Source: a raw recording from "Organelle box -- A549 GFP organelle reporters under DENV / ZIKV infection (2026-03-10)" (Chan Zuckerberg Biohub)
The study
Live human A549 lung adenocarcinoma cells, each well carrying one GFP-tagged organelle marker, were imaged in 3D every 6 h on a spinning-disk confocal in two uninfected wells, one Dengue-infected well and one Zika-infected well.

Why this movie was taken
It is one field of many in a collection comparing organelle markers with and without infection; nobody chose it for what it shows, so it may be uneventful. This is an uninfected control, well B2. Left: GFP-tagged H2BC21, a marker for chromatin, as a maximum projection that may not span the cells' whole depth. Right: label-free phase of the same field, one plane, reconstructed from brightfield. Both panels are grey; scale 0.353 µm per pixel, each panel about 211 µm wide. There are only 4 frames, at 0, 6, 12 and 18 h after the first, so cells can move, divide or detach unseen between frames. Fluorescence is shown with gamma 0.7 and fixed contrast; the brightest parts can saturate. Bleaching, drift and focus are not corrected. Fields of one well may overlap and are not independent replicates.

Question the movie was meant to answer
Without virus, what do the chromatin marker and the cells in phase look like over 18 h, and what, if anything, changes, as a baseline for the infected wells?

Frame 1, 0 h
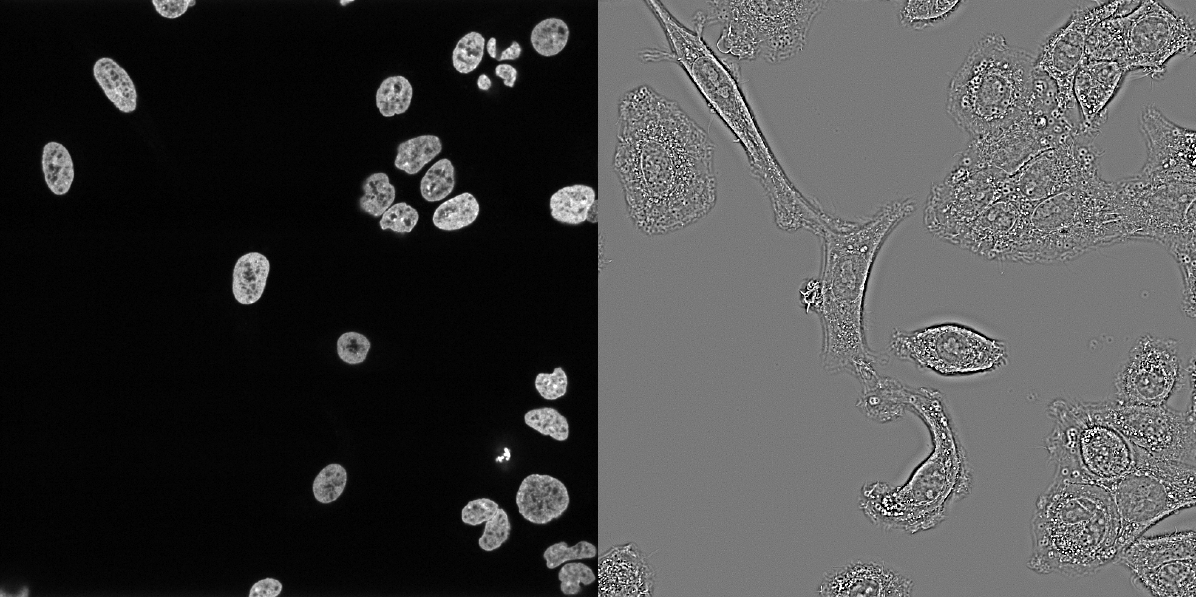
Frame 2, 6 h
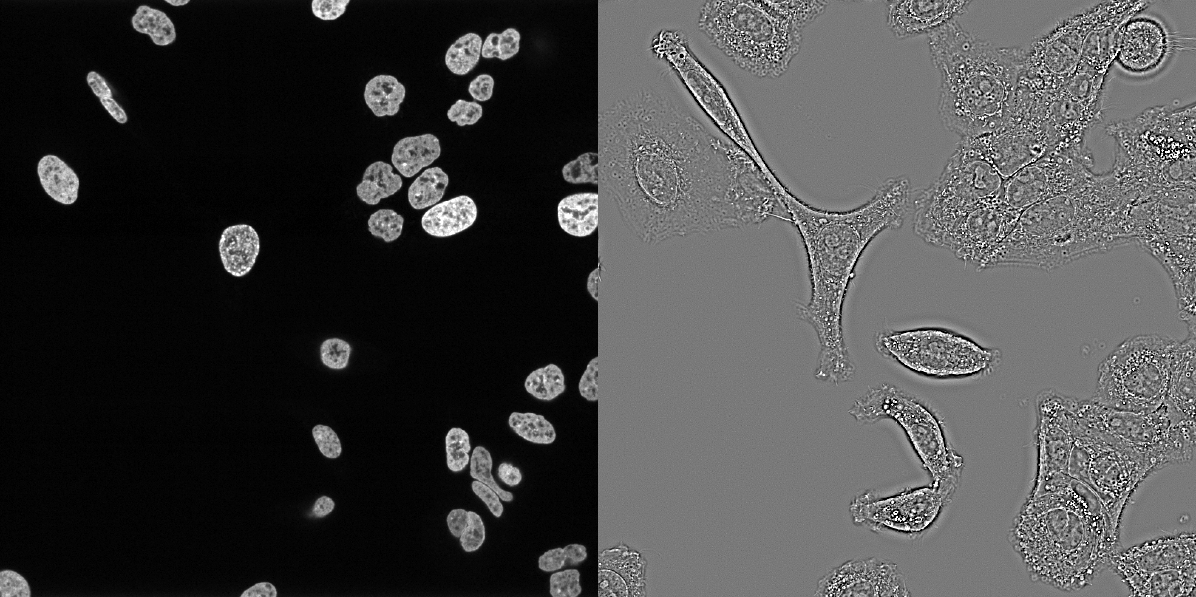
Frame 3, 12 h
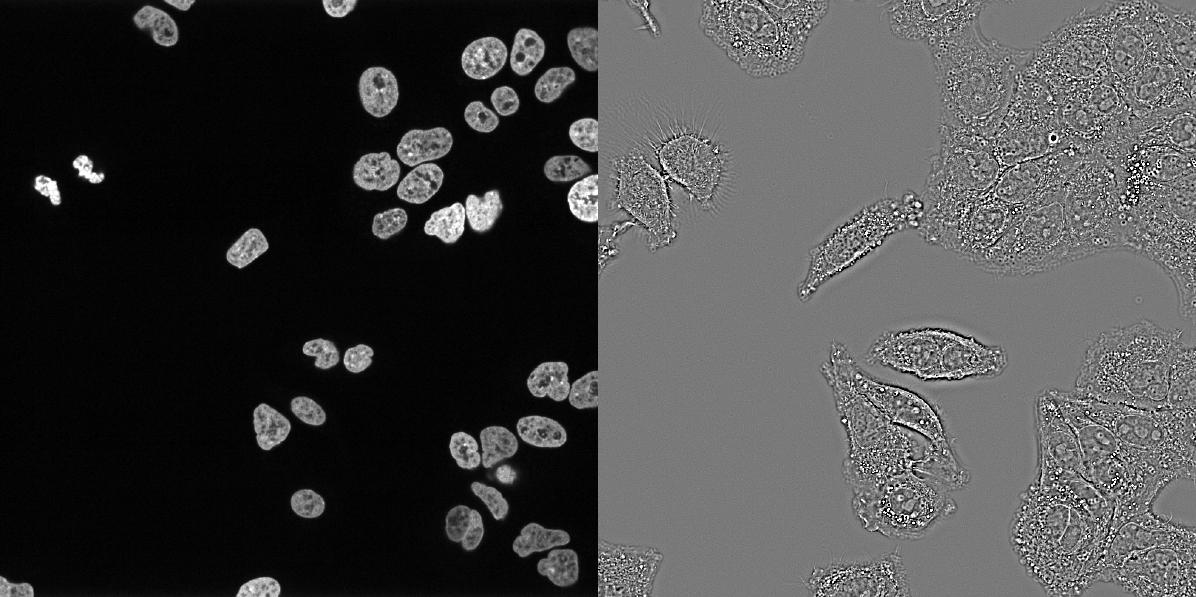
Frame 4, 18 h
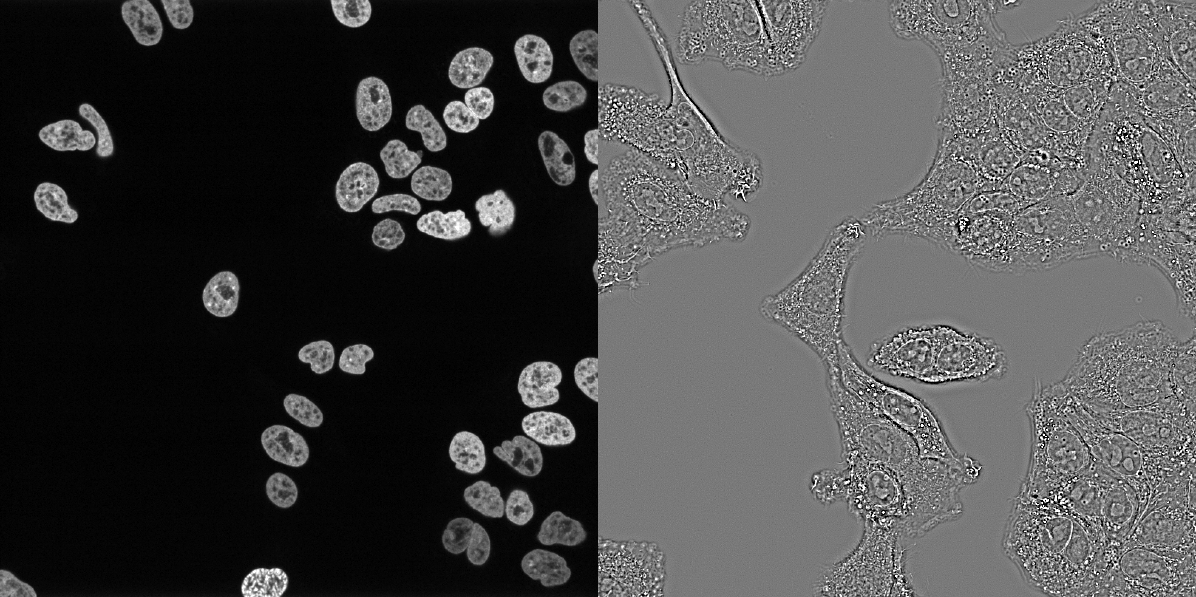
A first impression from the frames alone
Two neighbouring cells with fragmented chromatin follow different courses: one apparently gains a single nucleus, the other keeps two. Seen: at 0 h four small, interphase-textured bodies lie two on each side of a cell border. By 6 h one side has a bilobed nucleus and the other two separate small nuclei. By 12 h the first appears smooth and single, while the second pair remains separate to 18 h. Inference: these may be sisters from a faulty mitosis, with fragments reunited or always connected in one cell and sealed as separate nuclei in the other. Known: separate micronuclei usually stay separate until a later mitosis, so true interphase joining would be unusual. A hidden connection is the simpler explanation.

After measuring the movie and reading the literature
Bent new nucleus rounds up; neighbour may split
In an uninfected culture, what looked like four chromatin fragments are probably two young, bent sister nuclei seen partly out of focus; one becomes a single smooth nucleus, while its neighbour may end up with two.

What cannot be tested comes first. No division was filmed, frames are 6 h apart, and no z-stack or membrane marker is available, so sisterhood, two nuclei in one cell and any cause are inferences from one pair of cells.

A newly divided cell's nucleus is commonly bent at first and rounds up later (established knowledge). The first reader saw four fragments in two adjoining uninfected A549 cells, one cell ending with one nucleus and the other with two. The shapes are there, two on each side of a phase border, but "fragments" is doubtful.

In the upper cell, signal between the two pieces at 0 h is 3.8 times that expected from blur between separate bodies, whereas a separate-cell control shows no excess. They probably form one V-shaped nucleus. The test gives no significance level, because its upper bound was contaminated. The nucleus is bilobed with a seam at 6 h and smooth at 12 and 18 h, growing from 126 to 197 um2. No fusion is required. Two dimmer nuclei better account for the division of the cell that rounded up at 6 h.

In the lower cell, haze lies beside the pieces at 0 h, at a level reached by only 6 of 507 patches. The projection misses depth, since the rounded 6 h cell is almost dark, so it could have cut one bent nucleus into pieces. Two outlines persist later, and summed area is near the neighbour's at 12 and 18 h. Against two nuclei: the areas do not match at 6 h (175 vs 126 um2), the gap then holds 2.3 times the expected signal, the outlines overlap at 18 h, and brightness agreement is shared by 25 of 115 adjacent pairs. The joint-brightening test missed this pair and decides nothing. Two nuclei is only slightly better than even; an arriving cell or one folded nucleus remains possible.

Curved post-mitotic pairs are clear in 2 of 3 control movies. In 3 of 5 pairs all daughters could be followed by position, and all 6 later appear as one nucleus each. One split-looking daughter is in a last frame. Those pairs are more condensed at first, so the match in stage is imperfect.

The record has no paper and none was found. Nearest opened is PMC7072206, on doughnut nuclei after mitosis with occasional binucleate controls. A review finds no clear evidence for re-fusion of closed nuclei. What is left as new is one apparent difference between presumed sisters, unproven. The archive's z-stacks at 0 and 6 h would be the deciding test. The finding is mostly ordinary.

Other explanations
1. True fusion of separate nuclei in the upper cell: against, excess signal between the pieces at 0 h; for, a bright seam at 6 h, which a fold also gives, and saddles this high (71) occur between bodies read as separate. About 5%.
2. The smooth 12 h nucleus is a daughter of the neighbour that rounded up at 6 h: two other nuclei (135 and 143 um2; 0.300, 0.265) are dim like that neighbour at 0 h (0.345), the smooth one is 0.376. About 8%.
3. One lower nucleus came from another cell that moved in or was out of depth at 0 h; borders unreadable in phase at 6-18 h. About 25%.
4. The lower pair is one folded nucleus joined out of plane: supported by haze at 0 h, excess gap signal at 6 h (2.3x) and overlap at 18 h; against, two full outlines and no excess at 12 h. About 20%.
5. Apoptotic fragments: against, texture, little saturation and growth over 18 h. About 2%.
6. Faulty mitosis (lagging chromosomes, extra poles): not needed for the upper cell; untested for the lower.

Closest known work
Nearest opened: PMC7072206 (passages): excess TPX2 in RPE-1 gives doughnut-shaped chromatin from telophase that persists as doughnut nuclei, often with centrosomes inside; a few binucleated cells also in controls. Same: ring-like post-mitotic nuclei. Differs: overexpression, another line, no sister contrast.
PMC7289584 (review passages): says there is no clear evidence that closed nuclear membranes re-open and fuse, and its authors never saw micronuclei fuse with the primary nucleus. Argues against rival 1.
PMC7502055 (passages): HeLa H2B-GFP; most micronuclei persist, a minority are reincorporated at mitosis; the listed mitotic errors, including more than two daughter nuclei, are each 0.1-0.4% of all cells in controls without micronuclei. Differs: HeLa, etoposide, micronuclei.
PMC2851613 (passages): micronuclei from lagging chromatids or bridges, stable up to a cell cycle; hydroxyurea.
PMC10822581 (passages): toroidal nuclei as a marker of chromosomal instability in 80% of screened lines; the passages read are about still images.
Left as new: at most one unperturbed A549 pair in which apparent sisters differ, which is unproven.

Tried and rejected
Fusion of fragments: disfavoured by the excess signal at 0 h, not excluded. Saddle level as proof of continuity: withdrawn, because bodies read as separate reach 71 and 175. Brightness agreement as proof of a shared cell: withdrawn (25 of 115 adjacent pairs agree as well); the joint-brightening test missed the target pair because nearest-neighbour matching swapped positions (inference), so its zero is not counted. The 95% blur bound was contaminated and not used. Chromatin totals were not used, because a maximum projection is not additive. Saturation under 1% in these nuclei. No survey of binucleate cells was made, so no frequency is given.
Could the processing have produced it? Yes in part: a projection that misses depth can cut one bent nucleus into apparent pieces, most likely for the lower cell at 0 h. It could also hide a link at later times. Bleaching and fixed contrast cannot create the shapes.

